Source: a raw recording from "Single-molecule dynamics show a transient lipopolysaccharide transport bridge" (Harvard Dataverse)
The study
The authors label one subunit (LptA, B, C, D or E) of the machine that carries LPS from the inner to the outer membrane, and film it in bacteria (inferred to be live Escherichia coli) by TIRF, which lights only the side of each cell next to the coverslip.

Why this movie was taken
It is one of many recordings, with and without an inhibitor of LPS synthesis (LpxC), at the slow frame rate used for spot lifetimes. Grey is labelled LptB, the cytoplasmic ATPase of the inner-membrane complex; tag and dye are unknown. These cells were treated (inferred from file names; compound, dose and duration unknown). No stimulus is given during filming. Frames are 0.50 s apart, 0 to 74.8 s, the start of a 200 s recording. The view is a spot-rich 30.7 µm square, 0.080 µm per pixel, lightly smoothed, background-subtracted, with fixed contrast; the brightest objects saturate. There is no bleach or drift correction. Cell outlines are not shown. Spots can vanish by bleaching, blinking or leaving the lit zone; some may be dye on the glass.

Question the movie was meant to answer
How long do LptB spots last, and do they stay in place or move, when LPS synthesis is inhibited?

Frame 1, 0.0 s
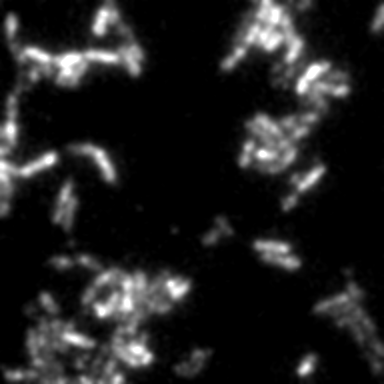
These bacteria, probably *E. coli*, build LPS at the inner membrane and must carry it across the periplasm to the outer leaflet of the outer membrane. From other work, a dimer of LptB sits on the cytoplasmic face of LptF and LptG and burns ATP to pull LPS out of the membrane. With LptC, this complex pushes LPS along a bridge of LptA to LptD and LptE in the outer membrane. Because outer-membrane proteins such as LptD barely diffuse, an LptB complex docked onto a bridge should stay put, while an undocked one should drift in the inner membrane. LpxC makes the first committed step of LPS synthesis, so inhibiting it starves the machine of cargo. In other work an LpxC inhibitor also led to loss of LptA and LptD, read as disassembly of the bridge (PMC8727689), so docking sites for LptB may be scarcer here too.

At this moment LptB is too densely labelled to follow molecule by molecule. Its signal fills isolated rods about 3 µm long and merges across clumps of touching cells, with only uneven patches inside. Neighbouring cells differ severalfold in brightness, probably through differences in labelling, expression or contact with the glass. The rods look intact, with no obvious swelling, but one frame cannot show movement, viability or transport. A few faint isolated spots lie on bare glass, probably stray dye. Single LptB spots could be read inside the cells only if bleaching thinned the signal a great deal.

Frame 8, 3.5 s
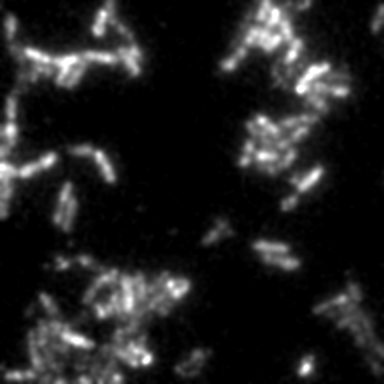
LptB is probably being redistributed within the inner membrane while the cells themselves stay still. Every rod and clump keeps its position and outline, as expected of immobilised cells over a time far too short for growth. Inside them, the signal shifts modestly. In one rod of the large lower clump, a bright patch near one end lasts through 3.0 s, then evens into a stripe by 3.5 s. Elsewhere, broad bright regions persist throughout. Lateral diffusion of undocked complexes could do this, since inner-membrane proteins diffuse at roughly 0.1 to 0.4 µm²/s in other work (PMC4276291), enough to cross a few tenths of a micrometre in half a second. However, at 3.5 s every cell looks narrower and the haze around it rises, so a focus change may explain much of that last step.

The long curved rod, about 5 µm from tip to tip, has a dimmer arm, and a narrow gap or step at its bend has come and gone since about 1 s. At that length it could be two cells end to end, or one cell with a constriction. Bleaching has barely thinned the label, so persistent patches are still crowds of LptB and cannot yet be read as docked complexes.

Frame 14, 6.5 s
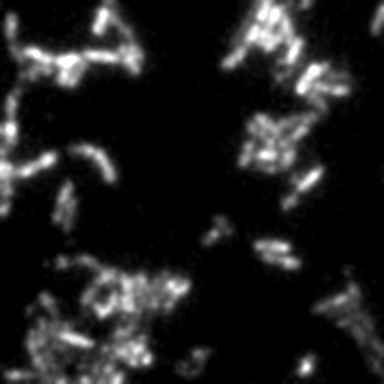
LptB keeps rearranging within cells that stay put, and the clearest case is the curved rod. Its dim gap at the bend persists through 4.5 s, then fills in, and by 5.5 to 6.5 s the signal runs unbroken around the curve. A finished division boundary should have stayed dark, so my earlier reading of two cells or a constriction is weakened; the gap was more likely a temporary thin spot in LptB density. Undocked complexes diffusing in the inner membrane could fill it in a second or two, although a small change in focus or contact with the glass could contribute.

Not all of the label evens out. In the column of cells at the left edge, one bright spot holds its place throughout these 3 s, while a short cell beneath the upper chain gains a brighter patch from about 5.5 s. The steady spot could include docked LptB, but a cell end, overlapping cells or a crowd with turnover would look the same. Bleaching has still not thinned the label enough to tell.

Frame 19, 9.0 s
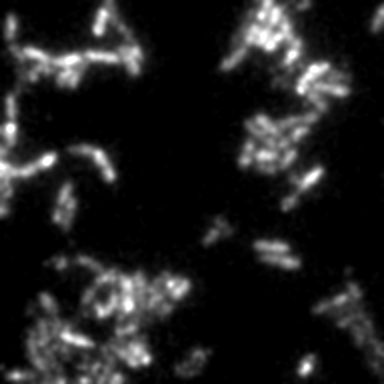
LptB keeps shifting along cells that themselves stay put, and some shifts reverse within a second. In the straight cell facing the curved rod, label is densest near the outer end almost throughout; only at 7.5 s does the inner end briefly outshine it, and by 8.0 s the outer end leads again, concentrating there by 9.0 s. Undocked complexes diffusing through the inner membrane could produce such exchange, though a one-frame swing fits chance fluctuations among blinking labels as well. The brighter patch in the short cell beneath the upper chain has dimmed into two weak lobes, so it was a transient crowd lasting a few seconds.

By contrast, the bright spot in the left-edge column still holds its place, as it has since filming began 9 s ago. That remains compatible with docking or with a crowd in turnover. Its centre saturates, so small gains or losses there are hidden. The curved rod stays continuous at its bend.

A sharp point beside the straight cell's tip appears only at 7.5 s, tighter than any LptB patch, so it is probably a detector hit, not a binding event.

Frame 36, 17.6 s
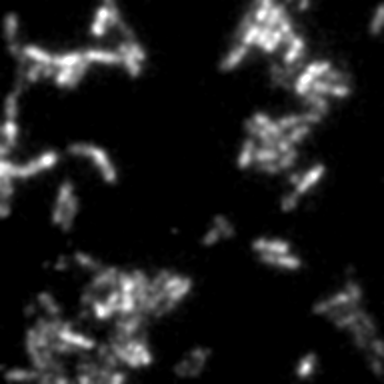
LptB keeps redistributing within fixed cells, and bleaching is beginning to show: the cells have lost nearly a tenth of their signal, bright and dim ones about equally. In the upright rod of the large lower clump, a dense patch at one end persists to about 14 s. It then weakens while the opposite end brightens, so the two ends are nearly equal by 16 s. Bleaching could thin the patch but not fill the other end, so LptB spreading along the inner membrane is the likelier cause, with blinking or focus possible additions. In the short cell beneath the upper chain, the bright patch that had dimmed by 9.0 s has returned by 17.6 s. Bleaching cannot explain that recovery either.

The left-edge spot has now held its place for nearly 18 s, slightly dimmer at the end. Whether it is docked LptB or a crowd in turnover remains open.

A faint spot on bare glass, lit for the first 4 s and then dark for about 6 s, has come back at the same place from about 10.5 s. It is probably stray dye that blinks, or a sticky patch that catches dye twice. Either way, immobility alone does not prove docking, and a disappearance alone does not prove release.

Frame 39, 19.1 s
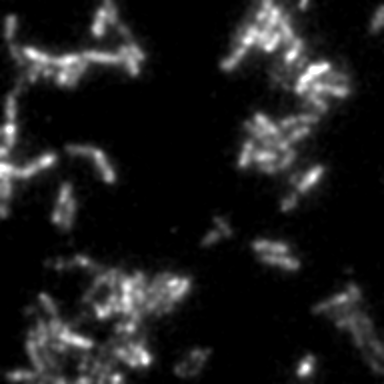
LptB keeps redistributing over this second and a half, but only over short distances within fixed cells. In the curved rod, label that ran as one bright stretch from the bend toward one end at 17.6 s separates by 18.1 s into a patch at the bend and another near that end, and both are still there at 19.1 s. In the straight cell facing it, the dense outer-end patch weakens into a longer streak. Undocked complexes moving through the inner membrane could produce both changes, with bleaching adding to the loss. Cells across the field also look crisper and narrower from 18.6 s, so a focus shift could exaggerate the separation.

In the short cell beneath the upper chain, the patch that had returned shrinks to a compact spot near one end, which then stays put for about 1 s. That is too brief to call docking. The left-edge spot persists, now for about 19 s, and its overlapping label still prevents a lifetime for a single LptB complex.

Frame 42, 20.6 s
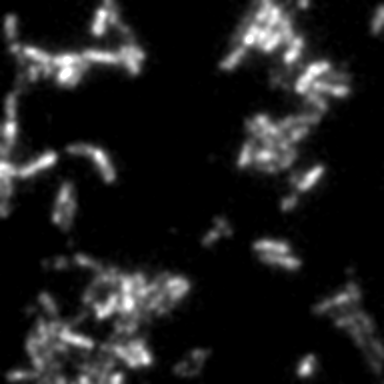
LptB continues to crowd and spread within fixed cells, with gains as well as losses that bleaching alone cannot explain. In the short cell beneath the upper chain, the compact spot stays near one end through 20.1 s, then brightens and enlarges sharply by 20.6 s. LptB arriving from nearby membrane could do this in half a second, as could dyes leaving a dark state. A field-wide focus or illumination change is less likely, because the patch gains about 17% while the cells as a whole gain only about 1%. The left-edge spot is no guide here, since its centre is saturated.

In the straight cell, the dense outer-end patch extends inward by 20.1 s, making the signal more even along the rod. In the curved rod, the end patch weakens while the one at the bend lengthens toward it, so their separation was short-lived. Diffusion of undocked complexes probably explains both shifts.

The left-edge spot has now held its place for nearly 21 s, but this is the persistence of a crowded site and not yet a binding time for one LptB.

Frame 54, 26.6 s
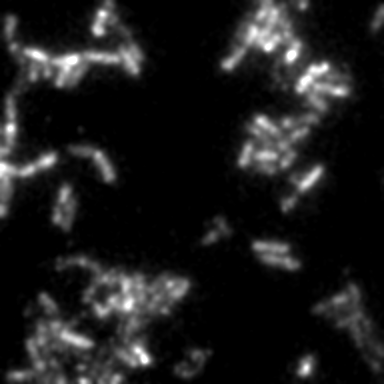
LptB crowds are dispersing and re-forming inside fixed cells, while bleaching probably lowers the total. Beneath the upper chain, the compact patch holds through 21.6 s, weakens by 22.6 s, partly returns by 23.6 to 24.6 s nearer the chain, then evens into two dim parallel stripes by 26.6 s. The brief recovery argues against bleaching alone; diffusion or blinking probably contributes. The two stripes suggest that this short cell could be two narrow neighbours, so some apparent movement along it may have been exchange of brightness between cells.

In the straight cell, label concentrates in the outer half, then thins in the middle. The curved rod dims, with one arm consistently weaker and a faint notch back at its bend, so the two-cell reading is open again.

The left-edge site has now persisted for nearly 27 s, still without revealing single-complex lifetimes. The spot on bare glass that had come back at about 10.5 s persists to 25.6 s and is lost by 26.6 s, while another appears above the curved rod from 24.6 s. Stray dye can therefore imitate both a binding event and its end.

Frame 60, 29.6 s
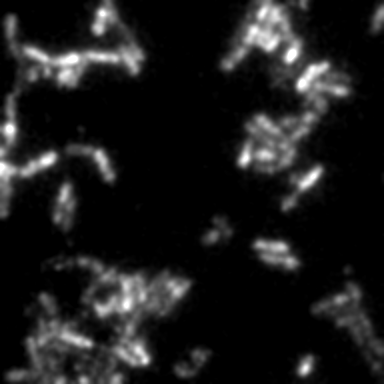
LptB keeps crowding and spreading within stationary cells, with no field-wide move toward either immobility or free mixing. Beneath the upper chain, the two dim stripes give way by about 27.6 s to a brighter patch, which flickers but is still there at 29.6 s, set apart from the chain. Diffusing complexes could regroup this way, but blinking could too.

In the large lower clump, one bright site holds its place for all 3 s while the label beside it fluctuates; a cell near its lower edge peaks around 28.1 s, then spreads into a more even signal. The curved rod keeps one weaker arm with an abrupt step at the bend. A step that diffusion does not erase favours two cells, though uneven contact with the glass remains possible.

The left-edge site has now lasted nearly 30 s, still as a crowd. The faint spot on bare glass above the curved rod persists from 24.6 s, about 5 s, so long-lived stray dye remains a confounder for docking times.

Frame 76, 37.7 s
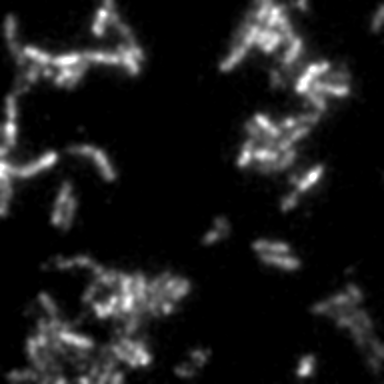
LptB is still mobile enough to break up dense crowds within seconds, yet one crowd now lasts much longer than its neighbours. In the cell at the lower edge of the upper-right clump, a compact patch holds through 32.1 s, then by 33.6 s gives way to a dimmer signal along more of the rod, which lasts to 37.7 s. Undocked complexes spreading through the inner membrane would both dim the patch and lengthen the signal; bleaching of the patch could also unmask label already there.

Beneath the upper chain, by contrast, label stays gathered in a compact patch for most of these 8 s, brightest near 32.6 s and only briefly weaker. Retained LptB would fit, but so would a crowd with steady turnover. In the clump below the upper-right one, a cell gathers label at one end around 32 to 36 s, then shows it along a longer stripe. The curved rod keeps its step at the bend, about 1.6-fold, and softens only at the end, so two cells and one unevenly lit cell both remain possible.

The left-edge site has lasted nearly 38 s, now with more label along the cell beside it, still a crowd rather than one complex's dwell. The faint spot on bare glass above the curved rod has lasted about 13 s, so long persistence alone cannot identify docking.

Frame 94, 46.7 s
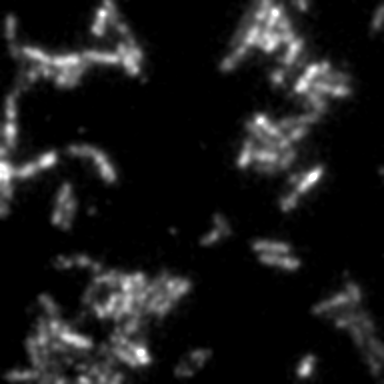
LptB continues to gather and disperse inside stationary cells, and even the most persistent site gains and loses label. The left-edge site dims from 38.2 s, is weakest near 39.2 s, recovers by about 41 s, is brightest around 42 to 44 s, then weakens again. A fixed set of bleaching molecules could not brighten by a quarter, so LptB exchange or blinking must contribute. A focus wobble at 40 to 41 s overlaps the rise but not the high level afterwards. Its roughly 47 s in place is therefore the lifetime of a site, not of one docked complex.

Beneath the upper chain, the long-lived crowd brightens once more at 38.7 to 39.2 s and is gone by 39.7 s, after about 10 s. More than a quarter of its signal goes in half a second, faster than bleaching thins the other cells, so LptB dispersing, or dyes going dark together, is more likely. In the large lower clump the opposite happens: one patch gains about a third by 43.2 s and stays bright to 46.7 s, so local crowds still form under treatment. In the straight cell, an inner patch appears at 40.7 s. The curved rod's step at the bend also sharpens then, but together with the focus wobble, so it says little about the cell.

The faint glass spot above the curved rod has lasted about 22 s. The twice-lit spot relights at the same place from about 45 s, and another near the rod lights up only around 46.5 s, so stray dye can look both long-lived and brief.

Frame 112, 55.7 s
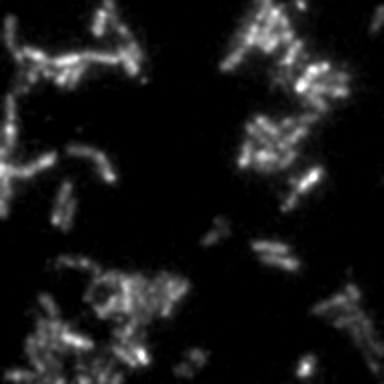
LptB still regroups within stationary cells, while bleaching probably lowers the total. A compact spot at the lower edge of the upper-right clump holds through 51.2 s, then gives way by 52.7 s to faint, spread-out label. LptB dispersing could do this, but so could bleaching or departure from the lit zone, so it is an end to the spot without a clear cause. In the curved rod, one tip stands out at 55.7 s because the bend has dimmed by about a third, not because the tip gained label. The whole field sharpens and dims slightly in that frame, so a focus change may exaggerate it.

The patch that had formed in the large lower clump still stands out through these 9 s, flickering, and one at the end of a narrow cell in the pair below the straight cell lasts as long, though its cell and neighbour show dimmer label elsewhere. Slowly exchanging or docked LptB would fit, as would uneven contact with the glass. Beneath the upper chain, two parallel stripes separate again, supporting two neighbouring cells.

The left-edge site reaches nearly 56 s. The repeatedly lit glass spot switches off at about 52 s, apart from a brief flicker, after its third spell, while the one above the curved rod persists. Even immobile dye therefore gives widely different lifetimes.

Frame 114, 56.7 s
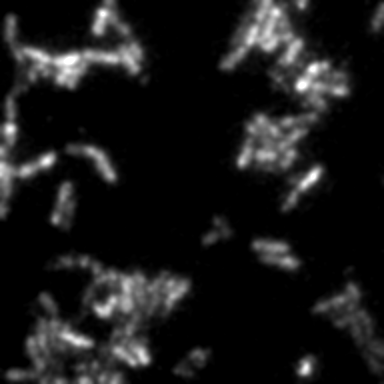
LptB-rich membrane now extends past the bend of the curved rod. At 55.7 s the bright label ended at the bend, with only one tip standing out; by 56.2 s, and more clearly at 56.7 s, it reaches about 0.9 µm farther, into the end of the weaker arm, whose signal there roughly doubles. The tip itself changes little, so this is not label leaving the tip. A wall at the bend should have kept the edge where it was, so one cell with a continuous inner membrane is favoured, though label gathering at the facing end of a second cell would look similar. At the rates measured for inner-membrane proteins in other work (PMC4276291), LptB could spread some 0.5 to 0.9 µm in 1 s, so diffusion could do this; blinking or changing glass contact could add.

In the straight cell, a nearly continuous signal separates into an inner and an outer patch by 56.2 s, and both remain at 56.7 s. Under the upper chain, the two stripes merge into a brighter mass, while one edge of the dark-centred group in the large lower clump gains more than half. The field had dimmed with a focus change at 55.7 s and recovers by only about 5%, so that cannot account for these gains, and neither can bleaching.

The left-edge site reaches about 57 s, still crowded. A small spot beyond the chain's end is brightest at 55.7 to 56.2 s and then drops back, but whether it is LptB or stray dye is unclear.

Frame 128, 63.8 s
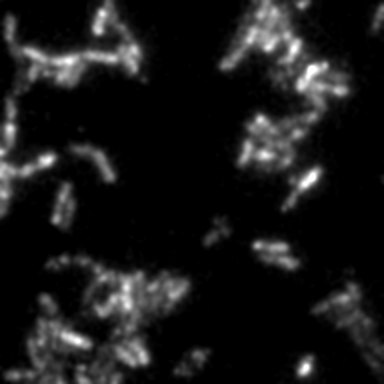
LptB still exchanges within stationary cells, but some regions keep recovering their excess label. In the straight cell, the separate inner patch merges into a streak by 57.7 s, reappears clearly at 62.8 s and weakens again by 63.8 s, while the outer end stays brightest throughout. Diffusing complexes could account for the changing inner label; the outer bias might reflect retained LptB, but closer glass contact would favour the same end repeatedly.

In the curved rod, label continues past the bend into the weaker arm until about 59 s, then the edge settles back at the bend. The extension was therefore a spell of 2 to 3 s, and the cause of the weaker arm stays open. Under the upper chain, the bright mass fades, regains a patch at 59.2 s and again around 61 to 62 s, then evens out. The lasting patch in the large lower clump weakens sharply after about 62 s, some 20 s after it formed.

The left-edge site reaches about 64 s, now dimmer and longer, still a crowd. The small spot beyond the chain's end remains visible. The glass spot above the curved rod persists faintly at about 39 s, so fixed dye still rivals long LptB dwells.

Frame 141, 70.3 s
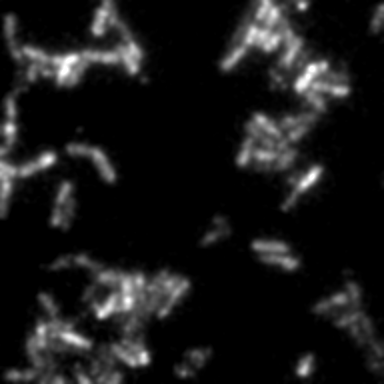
LptB is still moving between crowds and more even distributions inside stationary cells, more than a minute into filming. Under the upper chain, label that was diffuse at 63.8 s gathers at 65.8 to 66.8 s, spreads again by 68.3 s, and gathers once more by 69.3 s into an elongated patch that is still bright at 70.3 s. One edge of the dark-centred group in the lower clump is bright at 67.3 s, weaker at 69.3 s and bright again at 70.3 s. Bleaching cannot produce these gains; arriving LptB probably contributes, as may blinking or glass contact. The two sites do not rise and fall in step, so a focus change shared by the field is a poor explanation.

The opposite happens in the middle-right clump, where a compact patch has spread into a stripe along its cell by about 68 s, as expected if undocked complexes disperse. In the dim cells arching off the lower clump, weak beads change position between frames, suggesting mobile or blinking label, but they are too faint to track singly.

The left-edge site, at about 70 s, is compact again after its elongation, so it still reports a recurring crowd. The glass spot above the curved rod lasts about 46 s.

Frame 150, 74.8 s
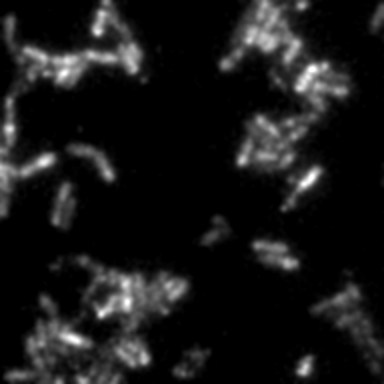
LptB is still being redistributed inside stationary cells at 75 s. In the straight cell, the densest label moves about 0.3 µm inward over the last 2 s but stays in the outer half, so the outer bias persists with only a small shift. Undocked complexes diffusing a few tenths of a micrometre could do this. Under the upper chain, the patch weakens from 71.3 s, rebounds at 73.3 s and, after a dip, is still compact at 74.8 s, so reversible exchange or blinking must add to bleaching. In the upright rod of the lower clump, one end is now about a quarter brighter than it was around 60 s and has kept the gain for several seconds. That points to LptB collecting there, although closer glass contact would look the same.

In the dim cells arching off the lower clump, the outer arm thins to an isolated bead from about 73.3 s. With so few labels left, bleaching, diffusion and exit from the lit zone look alike.

The left-edge site reaches about 75 s and the glass spot above the curved rod about 50 s. Treated cells thus show both mobile LptB and lasting sites, but single-complex dwell times cannot be read at this label density.

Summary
From other work, LptB burns ATP beneath LptF and LptG in the inner membrane to extract LPS; with LptC, the complex pushes it along an LptA bridge to nearly immobile LptD and LptE. Docked LptB should therefore stay put, while undocked complexes diffuse. LpxC inhibition removes the cargo, and in other work it also led to loss of LptA and LptD, read as bridge disassembly (PMC8727689).

At 0 s LptB filled intact-looking rods too densely to resolve single molecules. The cells stayed in place for 75 s without visible growth or division, while label inside them gathered and spread over seconds. Under the upper chain, a patch brightened at 20.6 s, stayed bright for most of about 29 to 39 s, then vanished by 39.7 s. In the curved rod, label reached about 0.9 µm past the bend from 56.2 to 59 s, then drew back. A left-edge site lasted throughout, dimming near 39 s and peaking around 42 to 44 s. The cells lost about 23% of their signal, probably by bleaching, but local gains require another process: LptB movement, blinking or changing glass contact. Brief focus changes, as at 3.5 to 4.5 s and 55.7 s, explain some of the small ones.

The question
The movie answers this only partly. LptB patterns change within treated cells, so some LptB is probably mobile (14 to 16 s, 31 to 37.7 s, 56 to 59 s). Some sites last: the left-edge site spans 0 to 74.8 s. Its recovery between 39.2 and 44 s shows that it is not simply a fixed set of bleaching molecules, so its duration is not one complex's lifetime. Single-complex lifetimes cannot be read because labels overlap. Fixed dye on glass lasted about 50 s (24.6 to 74.8 s), and another spot relit twice at one place, so neither persistence nor disappearance alone identifies docking or release.

Untreated recordings of the same date look different. In two of them LptB forms discrete spots over a dimmer background, some holding place for several seconds and a few for about 30 s. Spots that rise well above a place's usual level are about 5 to 40 times more frequent there than in three treated recordings, this one included, although overall signal loss was similar. Fewer docked complexes under the inhibitor would fit, but so would denser labelling of treated cells, which would blur single spots. Brightness scales may differ between recordings, so this is a lead and not a measured change in dwell time.

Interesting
First, LptB crowds recur at the same places, notably the left-edge site, which is about 0.8 µm wide against 0.5 µm for a single glass spot. The recurrence is clear, the cause uncertain: a membrane region that repeatedly captures LptB, or only a cell end or overlap. Sparse photoactivated LptB imaged with labelled LptD and a membrane dye would separate these.

Second, neighbouring cells keep severalfold differences in LptB signal for 75 s; one bright rod in the lower clump stands out from 0 to 74.8 s. This might mean unequal expression, dye entry or glass contact. If the dye was added from outside, LPS depletion could let more in, a guess that could also make treated cells look more densely labelled. A second fluorescent reporter and quantitative widefield imaging of treated and untreated cells would test this.

Third, about three quarters of the label survives 75 s of illumination. LptB diffusing in from the unlit side of each cell may replace bleached molecules, though a stable dye would do the same; I am unsure. Fixed cells under the same illumination, and bleaching of the lit face followed by recovery in the dark, would distinguish them.

